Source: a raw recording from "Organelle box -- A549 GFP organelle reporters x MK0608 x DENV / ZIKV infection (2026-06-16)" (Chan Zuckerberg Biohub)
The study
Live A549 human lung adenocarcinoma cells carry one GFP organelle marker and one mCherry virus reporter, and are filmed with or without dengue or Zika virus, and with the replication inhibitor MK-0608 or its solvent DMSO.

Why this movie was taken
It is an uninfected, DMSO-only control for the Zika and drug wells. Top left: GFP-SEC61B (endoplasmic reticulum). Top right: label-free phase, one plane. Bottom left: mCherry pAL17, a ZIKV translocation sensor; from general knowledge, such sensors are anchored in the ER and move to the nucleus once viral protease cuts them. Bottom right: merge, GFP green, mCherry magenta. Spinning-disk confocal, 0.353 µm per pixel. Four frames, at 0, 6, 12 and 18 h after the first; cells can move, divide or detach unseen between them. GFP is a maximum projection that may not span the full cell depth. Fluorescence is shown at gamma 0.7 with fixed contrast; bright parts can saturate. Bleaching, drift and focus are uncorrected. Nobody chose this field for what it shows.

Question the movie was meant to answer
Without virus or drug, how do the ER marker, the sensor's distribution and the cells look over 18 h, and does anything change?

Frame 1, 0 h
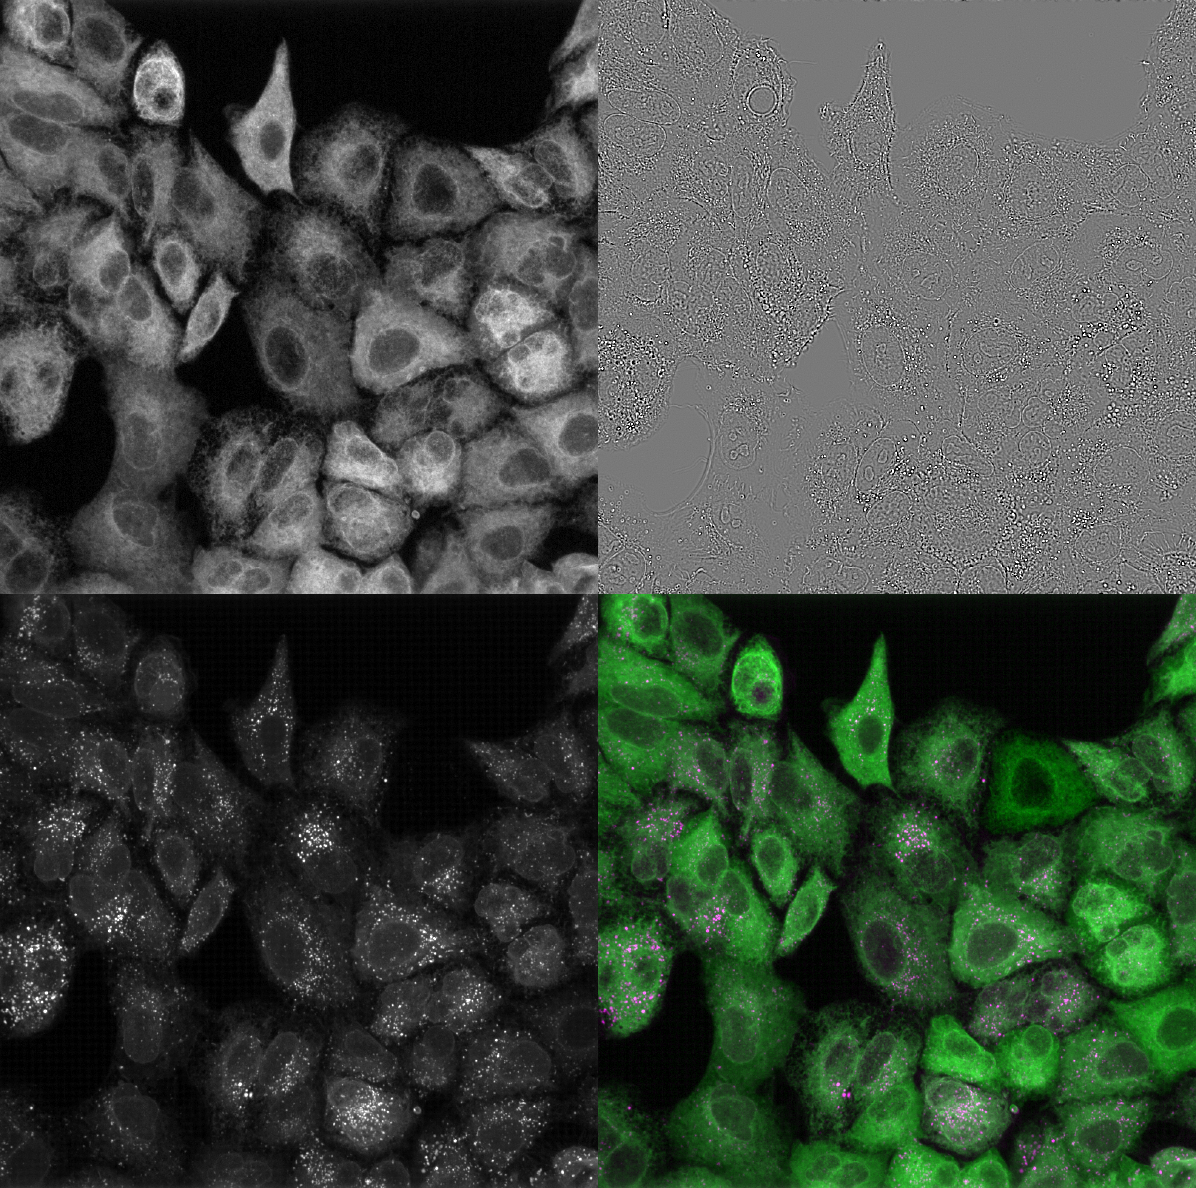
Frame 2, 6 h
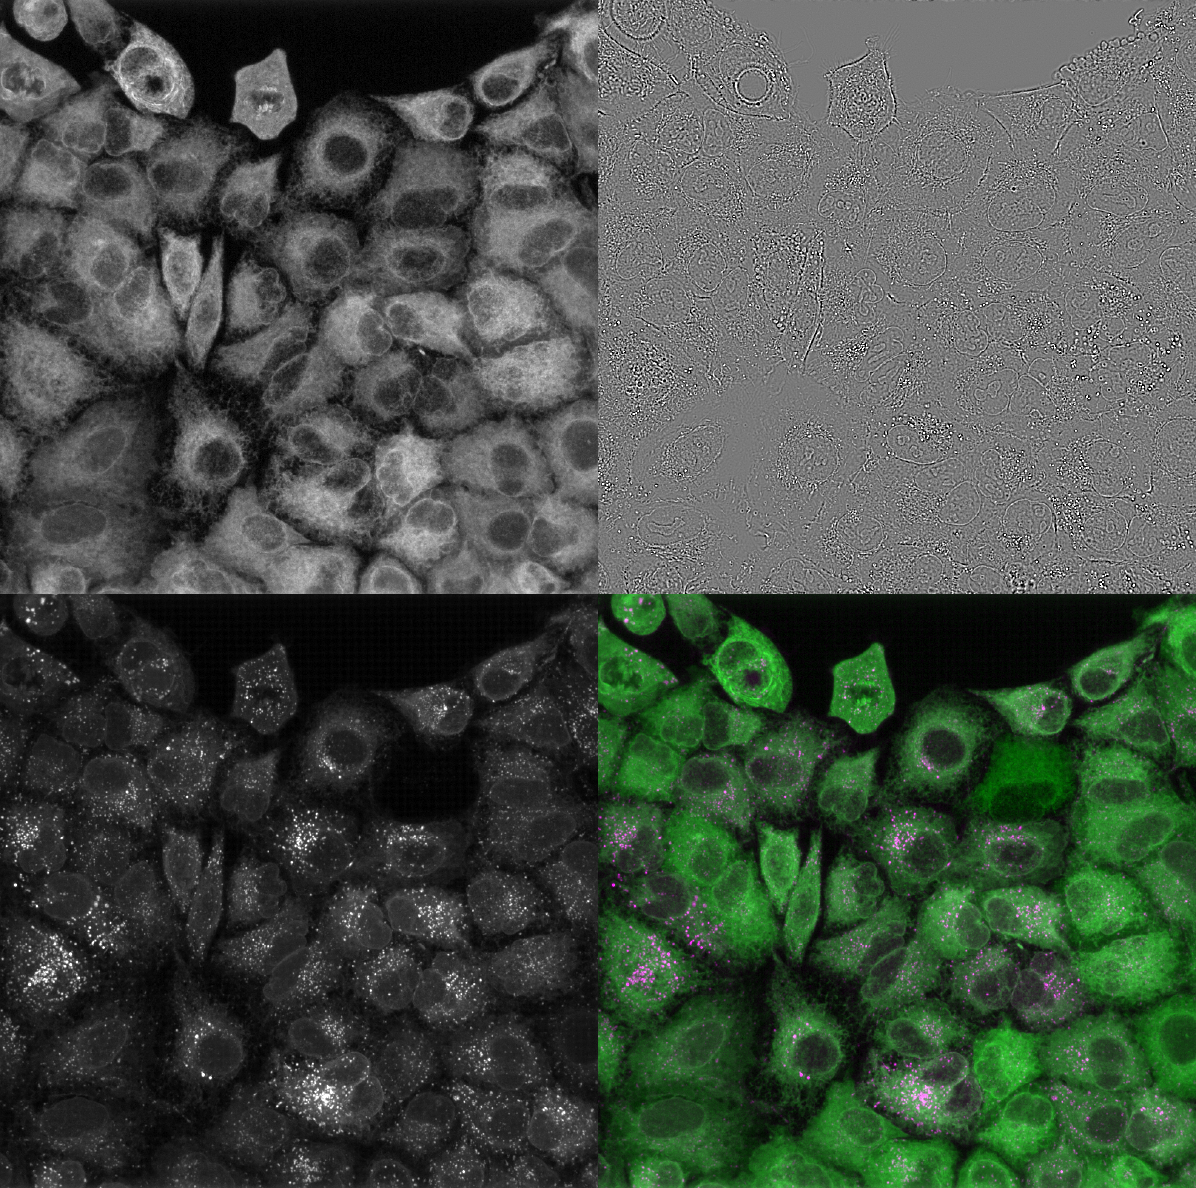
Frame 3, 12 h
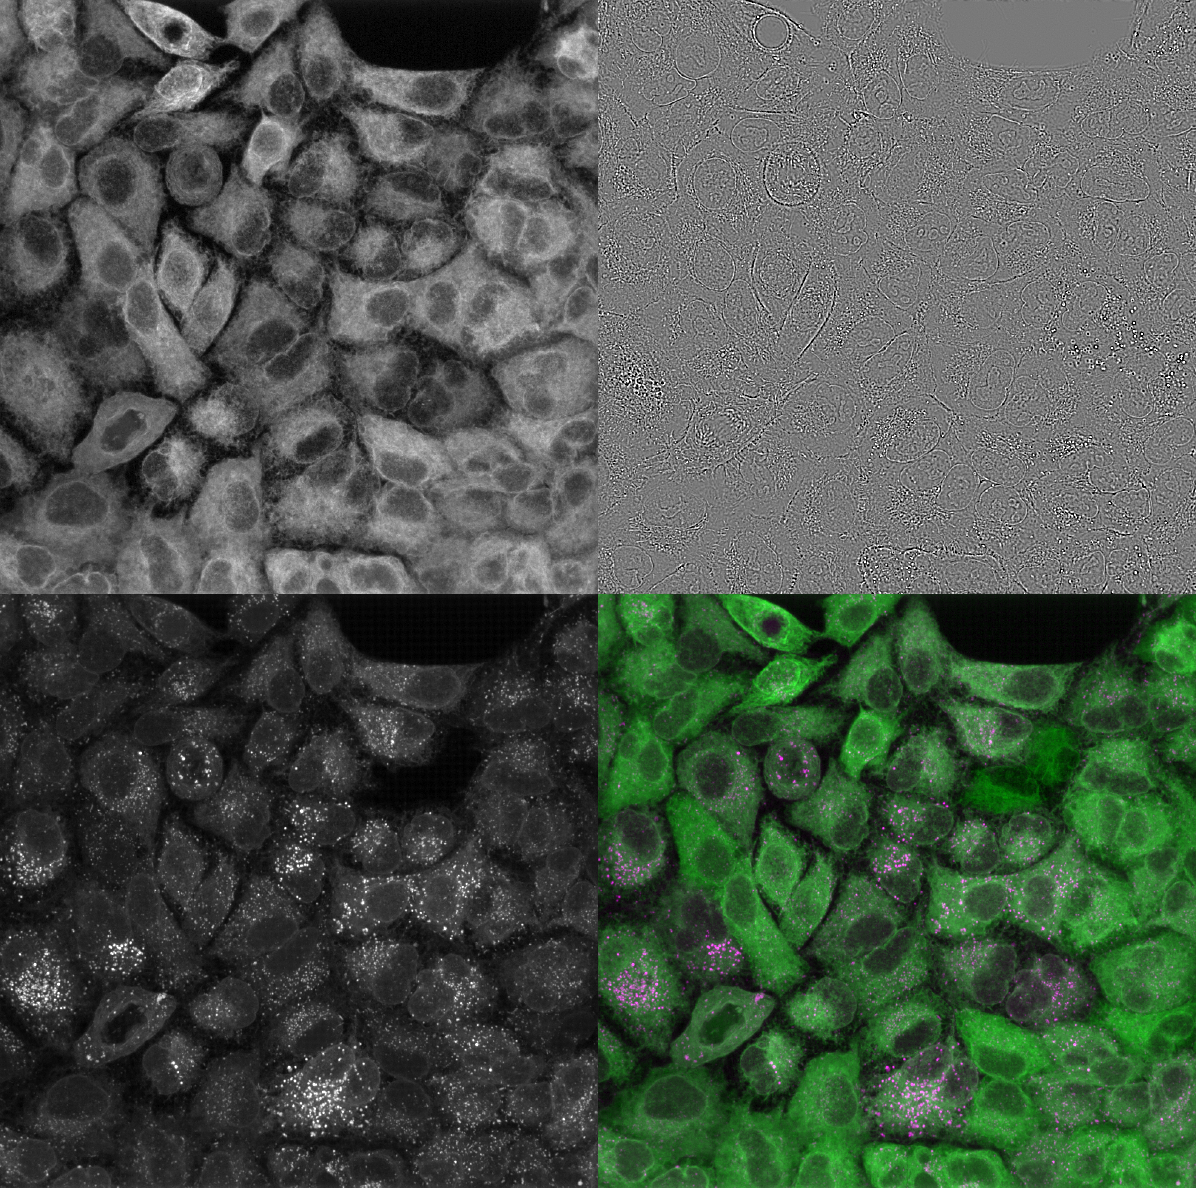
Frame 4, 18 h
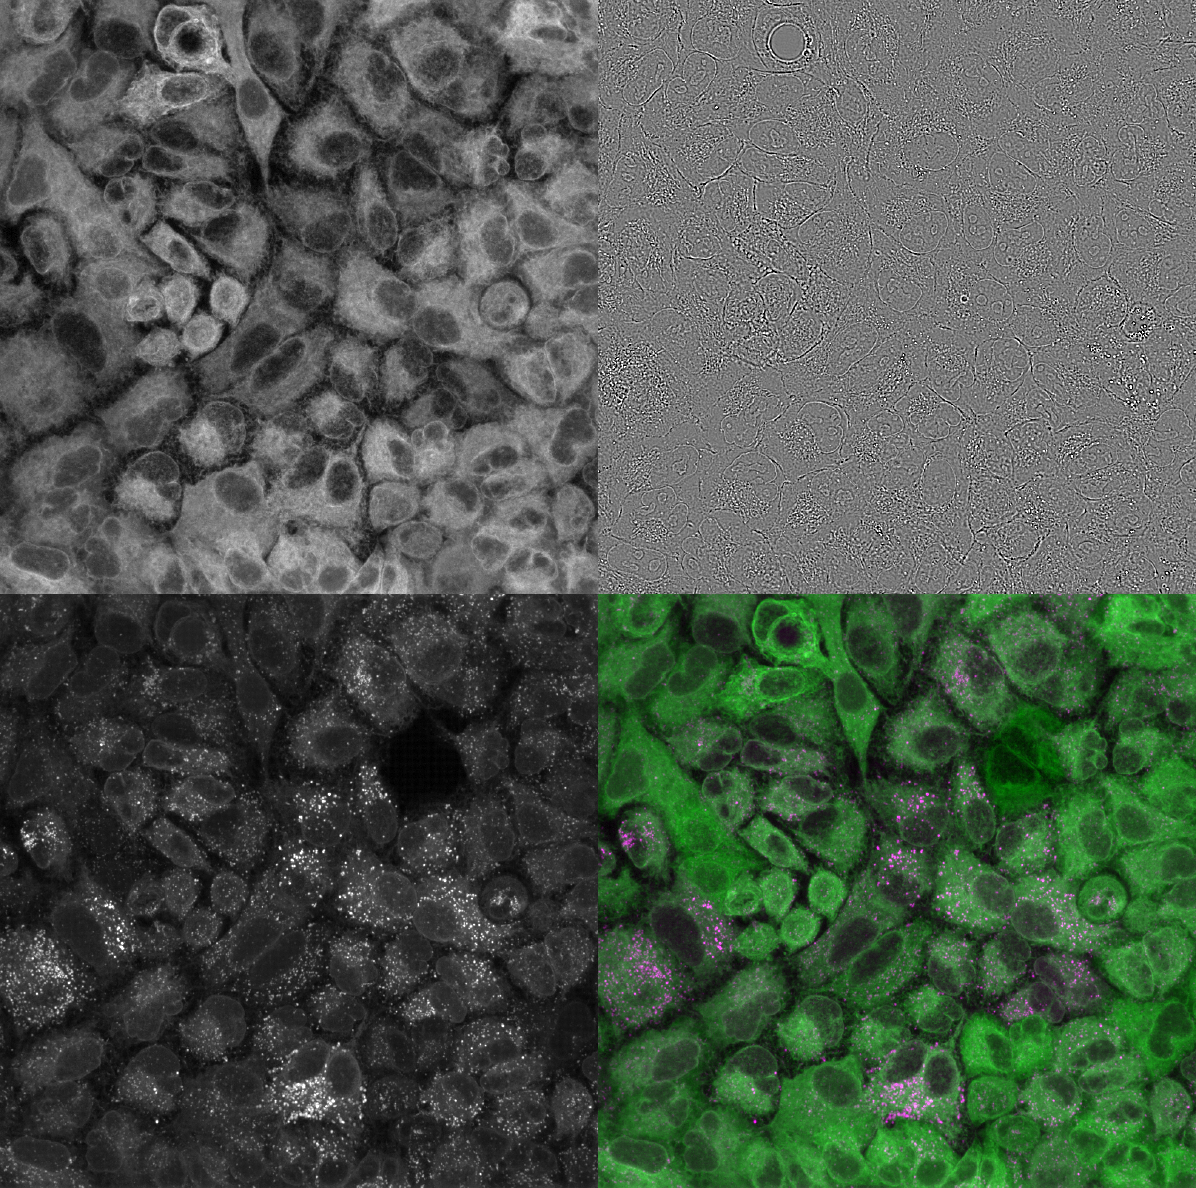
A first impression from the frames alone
A large ER-excluding compartment persists and appears to grow for 18 h, with sensor-channel signal inside it. Seen: one cell changes from compact to spread, narrowed and round again but keeps a single round, ER-poor body, measured earlier at about 10 to 13 µm. By 18 h the nucleus curves against it, and the cell remains bright in SEC61B. The body looks dim but magenta-tinted in the merge, because SEC61B falls inside to about a tenth of the surroundings while sensor signal stays at three-quarters or more. Inference: overlying ER should contribute to both channels, so it explains the tint poorly. A swollen endolysosomal or macropinocytic vacuole holding acid-resistant mCherry fragments would fit, as would autofluorescent fluid or a degraded engulfed cell. A vacuole this large surviving so long without virus or drug is unusual and could mislead anyone scoring virus-induced vacuolation.

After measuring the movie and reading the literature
One uninfected cell keeps a giant fluid-like vacuole
In an untreated, uninfected well, one lung cancer cell kept a single smooth sphere about 10 to 13 micrometres wide in all four pictures over 18 hours; it holds almost no ER signal but probably some even red reporter-channel glow, and its origin was not tested.

What could not be tested comes first: there are no z-stacks, reporter-free cells, or lysosome, membrane or uptake labels, so what the body is and how it arose remain inference. Everything below concerns one cell.

One cell at the open edge of an uninfected, solvent-only A549 sheet carries a single large round body in 4 of 4 frames. In phase it is an almost perfect circle with a nearly textureless interior, 9.9, 12.0, 12.0 and 13.1 µm across at 0, 6, 12 and 18 h. The cell spreads, elongates and rounds again, and by 18 h its nucleus bends around the body. The first reader saw this correctly.

The ER marker drops to 6-18% of its surroundings inside, while mCherry stays at 65-116%, even and flat to the centre. A cell without the reporter reads nearly zero in mCherry, so camera offset is not the cause. At 0 h the body is a crisp red disc brighter than the cell's own nucleus and cytoplasm. It exceeds the own nucleus in 3 of 3 measurable frames. But it exceeds only 11 of 14 other nuclei, and 5 of 8 at 18 h. I judge luminal red signal likely early and unproven late.

Could processing have made it? The body itself appears independently in phase and GFP, with different sizes but the same place, so projection did not create it. Projection could affect the red claim, because the record does not say how mCherry was projected. A single phase plane, downsizing and four frames limit the growth claim. The ER hole is larger at 12 and 18 h but not at 6 h (7.4, 7.1, 8.8, 9.9 µm), while the ring grows mainly between 0 and 6 h. Growth is suggested only.

The best inference is a fluid-filled endolysosomal, macropinocytic or old engulfment vacuole. mCherry can survive in lysosomes, and red puncta lie near the rim. Missing ER marker says nothing about acidity. The nearest paper opened, on entosis in attached cancer cells, reports a last stage over 24 h with a shrinking vacuole and debris; this one is empty and does not shrink. A secretory lumen or autofluorescent droplet remains possible.

The detector found no such body in 0 of 5 other movies, although it recovered 120 of 120 synthetic full-contrast rings and lost most at half contrast. The absence therefore covers only conspicuous, in-focus rings. This is a rare single-cell event, useful as a caution that one giant vacuole can occur without virus or drug; no frequency follows.

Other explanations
1. Lumen mCherry is overlying or out-of-focus cell signal, because the channels may be projected differently (about 0.2; concerns the mCherry claim only, so it is not part of the same sum). For: nuclei carry a similar floor, R 36-76; mCherry projection is not stated. Against: at 0 h a bounded disc brighter than nucleus and cytoplasm; above own nucleus in 3 of 3 frames; flatter than nuclei (CV 0.07-0.08 vs 0.10-0.52; puncta inflate some nuclear values).
2. Intracytoplasmic secretory lumen or trapped medium (about 0.2). For: smooth, single, indents nucleus. Against: needs autofluorescence or released reporter to explain red.
3. Giant lipid or other homogeneous droplet (about 0.1). For: smooth sphere; fringe polarity did not settle refractive index. Against: size and even red signal.
4. Nucleus or micronucleus with cleaved sensor (under 0.02). Against: separate nucleus at 0, 6 and 18 h; cleaved-sensor nuclei in the Zika well read roughly 160-270.
5. Live or recently engulfed cell (under 0.05). Against: no ER, nucleus or texture inside.
6. Growth versus changing optical section or cell shape: undecided. A fixed 13.1 µm sphere would look 9.9 µm if cut about 4.3 µm off centre (geometry). Two measures agree that 18 h is larger than 0 h, but disagree over intervals.
7. Dilution of a fixed pool: R times volume is 51k, 64k, 64k, 66k, so it rises 25% from 0 to 6 h rather than staying constant, and the own nucleus also dims (80, 45, 49); bleaching or flattening fits as well.

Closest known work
Nearest: PMC5624876 (opened, passages): entosis in attached A431 and MCF7 cells at 1.5-2%; inner cell in a large vacuole, final stage over 24 h. Same: large long-lived vacuole in an adherent cancer cell. Differs: there engulfment was watched, debris was visible and the vacuole shrank at the last stage; here it is empty and does not shrink, and engulfment is not seen.
PMC7822940 (opened, passages): vacuoles with dying inner cells acidify, seen with acid-stable keima. Differs: engulfment watched directly, other cell lines.
PMC3931630 (opened, passages): mCherry cut from fusions in lysosomes stays fluorescent. Differs: ordinary lysosomes, lysosomal proteins.
PMC10907354 (search opening only): crescent host nucleus as an entosis sign.
PMC9267113 (search opening only): drug-induced macropinosome-derived vacuolation in A549.
LEFT AS NEW: only a single description of an empty, non-shrinking giant vacuole with probable red-channel content in an untreated A549 cell.

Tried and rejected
Red-excess (R>G) patch search: rejected as a vacuole detector, because ordinary nuclei, puncta-rich cells and sensor-positive Zika nuclei also score. Phase polarity against a free cell edge: ambiguous. Signal times volume as proof of dilution: not separable from bleaching. Absent GFP as acid quenching: rejected, the marker is an ER membrane protein. Hand-placed nuclear seeds with inside/outside GFP of about 1 or more missed nuclei and were dropped; the 14 kept are hand-picked, none at 12 h. Own-nucleus values depend slightly on patch (median 47 or 49 at 18 h). A folder other8 that I had not opened by name scored no ring above 2.3 and is not counted.

